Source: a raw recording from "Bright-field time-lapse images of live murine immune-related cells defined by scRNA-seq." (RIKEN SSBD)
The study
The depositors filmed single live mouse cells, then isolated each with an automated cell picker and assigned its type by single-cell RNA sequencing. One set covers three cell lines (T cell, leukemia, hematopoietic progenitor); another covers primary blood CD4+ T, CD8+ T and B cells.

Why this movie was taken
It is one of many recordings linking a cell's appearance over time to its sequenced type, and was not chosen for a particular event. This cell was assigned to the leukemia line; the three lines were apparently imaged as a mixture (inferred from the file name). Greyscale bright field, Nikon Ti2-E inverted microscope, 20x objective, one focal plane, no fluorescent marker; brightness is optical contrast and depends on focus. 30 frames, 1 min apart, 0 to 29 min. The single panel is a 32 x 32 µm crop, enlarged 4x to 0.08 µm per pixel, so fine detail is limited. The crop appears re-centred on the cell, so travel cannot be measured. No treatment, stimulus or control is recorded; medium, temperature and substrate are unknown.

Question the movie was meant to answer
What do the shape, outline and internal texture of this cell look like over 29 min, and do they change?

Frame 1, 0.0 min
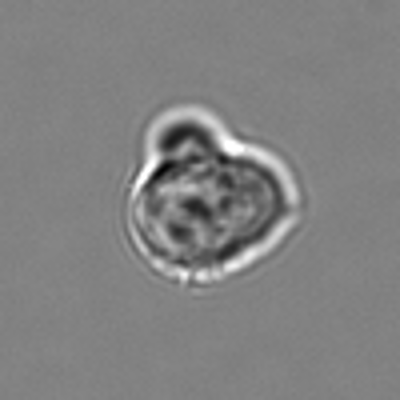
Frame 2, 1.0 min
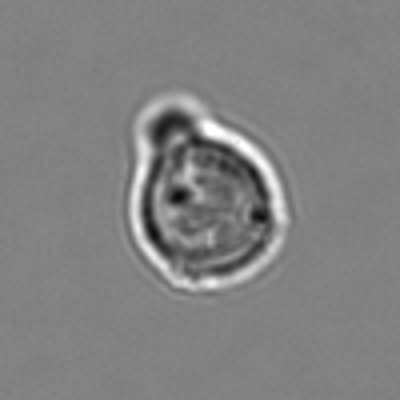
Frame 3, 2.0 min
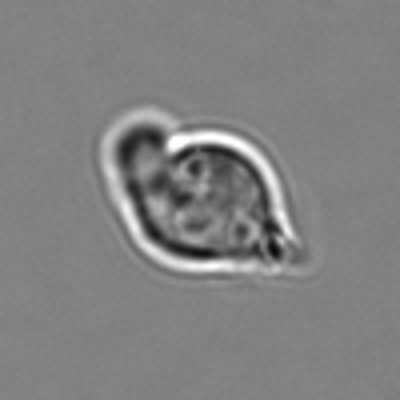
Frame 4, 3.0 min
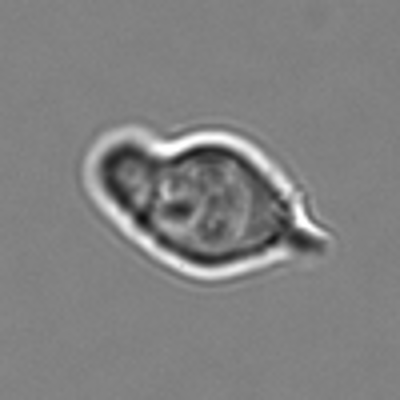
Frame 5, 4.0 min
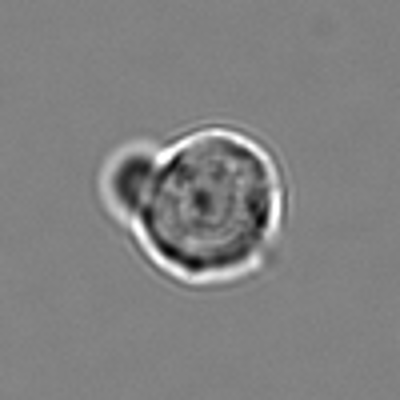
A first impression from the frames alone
The dome may act as a foot: the cell swings and extends about it for 20 min, then it lets go and trails. Seen: at 2-4 min the end opposite the dome reaches out and is withdrawn while the dome hardly moves. At 14-16 min the far end extends about 6 µm and returns about 4 µm while the dome side moves far less. Between about 4 and 20 min a faint background mark shows only a few µm of net displacement despite constant protrusion. From 20 to 28 min the same mark gives about 16 µm of travel, with the dome carried behind. Established: leukocyte advance can be limited by rear release, and uropods can carry adhesion receptors. Inference: early protrusions may fail because the rear is held, and migration starts when that hold weakens. The notes treat the dome mainly as a passive rear marker. The alternative is that the front was simply too short-lived to move the cell.

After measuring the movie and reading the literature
One leukemia cell pivots on a fixed spot
In one of four mouse leukemia cells examined, a small spot at one end stayed in place for 25 minutes while the rest of the cell swung and stretched around it, and then within about two minutes the spot moved off with the cell.

No test of contact or adhesion can be made from these files, and the full pattern appears in one of four leukemia cells, the one where it was first noticed. Within that limit, the movement itself is clear.

A white blood cell that crawls must let go at the back as well as push at the front. Re-centring normally hides travel, but the faint background registers in every frame with residuals near 0.05 µm, and two ring marks keep their positions. In this frame the dark knob at one pole, found without assuming where it should be, stays within 0.71 µm rms for 25 min, while the cell centre spreads 3.8 µm and the far end 10 µm. No shuffle of knob positions in 20,000 was as tight. The body swings about 150° around it. From 10 to 20 min the evidence is weaker: the knob no longer projects, and a dark spot at the same place is taken to be it.

The first reader was right in substance but wrong in timing. From 20 to 25 min the body advanced 7.8 µm and lengthened while the knob moved 0.8 µm. The knob then moved 5.8 and 4.1 µm in successive minutes and trailed. Because the background marks may lie in the optics, a stage shift at that moment is unlikely but not excluded.

The best explanation is a uropod-like rear adhering to the dish and released after a lasting front stretched the cell. The fixed spot, the stretching and the departure are seen; contact, adhesion and the claim that the hold defeated earlier protrusions are not tested. Early fronts were also brief and changed direction, which may explain the poor travel equally well. A gripped particle is less likely, because the knob changes shape with the body. T cells on ICAM-1 often hold the uropod off the surface, which counts against a foot.

Of five other movies, none shows a hold followed by release. One leukemia cell holds its dome end for about nine minutes. Two leukemia cells generally carry their knobs. Two T-line cells have no lasting knob and do not travel either. A knob is therefore not always a foot, and staying put does not require one.

The record is silent and no source paper was found. The nearest paper opened describes T-cell uropods anchoring to collagen fibres and then detaching; long rear holds are known in neutrophils and calpain-inhibited T cells. What remains new is one cell's long swivel about a fixed knob. Contact imaging, fixed beads and a non-adhesive surface would settle it.

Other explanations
1) Fixed optical or dish spot mistaken for the dome: the spot deforms, is continuous with the cell and leaves with it; nothing visible remains in frame 27. About 3%.
2) Stage or dish shift imitating release, if the background marks are in the optics. For: from 25 to 26 min dome and centroid move nearly alike (5.8 and 6.5 µm), and the marks were not shown to be on the dish. Against: the next step differs (4.1 and 2.8 µm), the dome closes on the centre (7.1 to 5.7 µm), and the spot had been steady for 25 min. About 10% for the release; it does not explain the hold, since a drifting dish would have moved the dome. Not tested.
3) The cell grips a stuck particle or fragment, later pulled free. For: round, dark, textureless knob. Against: a broad lobe continuous with the body in frames 3-4, tapered or flat in frames 8-12. About 12%.
4) No hold; passive rear and short-lived fronts. For: early fronts last 1-2 min and change direction, and release follows the only front that kept direction for about 5 min. Against: the dome stays while the body swings about 150° and advances 7.8 µm. Sole cause of the fixed dome about 10%; as the reason for poor early travel it is about as likely as the hold. The shuffle test does not model this rival.
5) Whole cell merely stationary, like the T-line cells. Against: the centre spreads 3.8 µm around a 0.7 µm spot. About 3%.

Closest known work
NEAREST: PMC2276041 (opened at passages): T cells in 3D collagen; the uropod transiently anchors the cell to fibres, then detaches, described as apparently passive. Same: rear anchor, then release. Differs: T cells, fibres, anchoring during migration; no 25-min pivot in the passages read.
PMC13694715 (opened at passages): neutrophils held at the vessel exit, about 12 min in wild type and over 30 min in about 80% of Gpr84-deficient cells; some undulating elongated uropods before detaching. Same: long rear hold and release. Differs: in vivo, vessel wall.
PMC2994845 (opened at passages): calpain-inhibited T cells stay attached at the rear, elongate, and forward movement ruptures the link. Differs: the uropod shape is lost when the rear sticks; control cells hold it off the surface.
PMC8058417 (opened at passages): VLA-4 adhesiveness is greater at the rear, LFA-1 at the front; a possible basis, no pivoting in the passages read.
PMC10431918 (search result only): CD31 promotes uropod detachment. PMC12238381 (search abstract only): AML blasts fail to polarise on stromal contact.
LEFT AS NEW: only the long swivel through about 150° about a fixed knob, in one unstimulated (on record) leukemia-line cell.

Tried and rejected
PROCESSING: no projection or averaging was applied to the frames. Re-centring hides travel and was undone by registration; it cannot by itself create a point fixed against the background. The 4x enlargement limits detail but not µm-scale positions. The 32 µm crop removes the old site after frame 27, and 1-min sampling means the release may have taken one to two minutes.
MEASUREMENTS AGAINST OR WEAK: the registered-mean test also gave p=0.007 in a T-line movie (-21.3, permuted median -18.9), so its p value alone is not specific; the effect is larger in the main movie (-40, permuted -12, unregistered -21). Windows in a check were chosen by hand. Plate13_42 gave no fixed spot (p 0.66, 0.22, 0.45) and plate13_54 none in frames 11-20 (p 0.27). Frames 11-21 of the main movie are the weakest stretch. No tether or residue at release; the raised-gain view saturated and told nothing.
LIMITS: darkest-blob tracking is not meaningful without a dome; the far-end point jumps between protrusions; plate13_42 registration is weaker (109 of 435 pairs, one weak link at frames 18-19). NOT TESTED: whether the background marks belong to the dish or the optics.

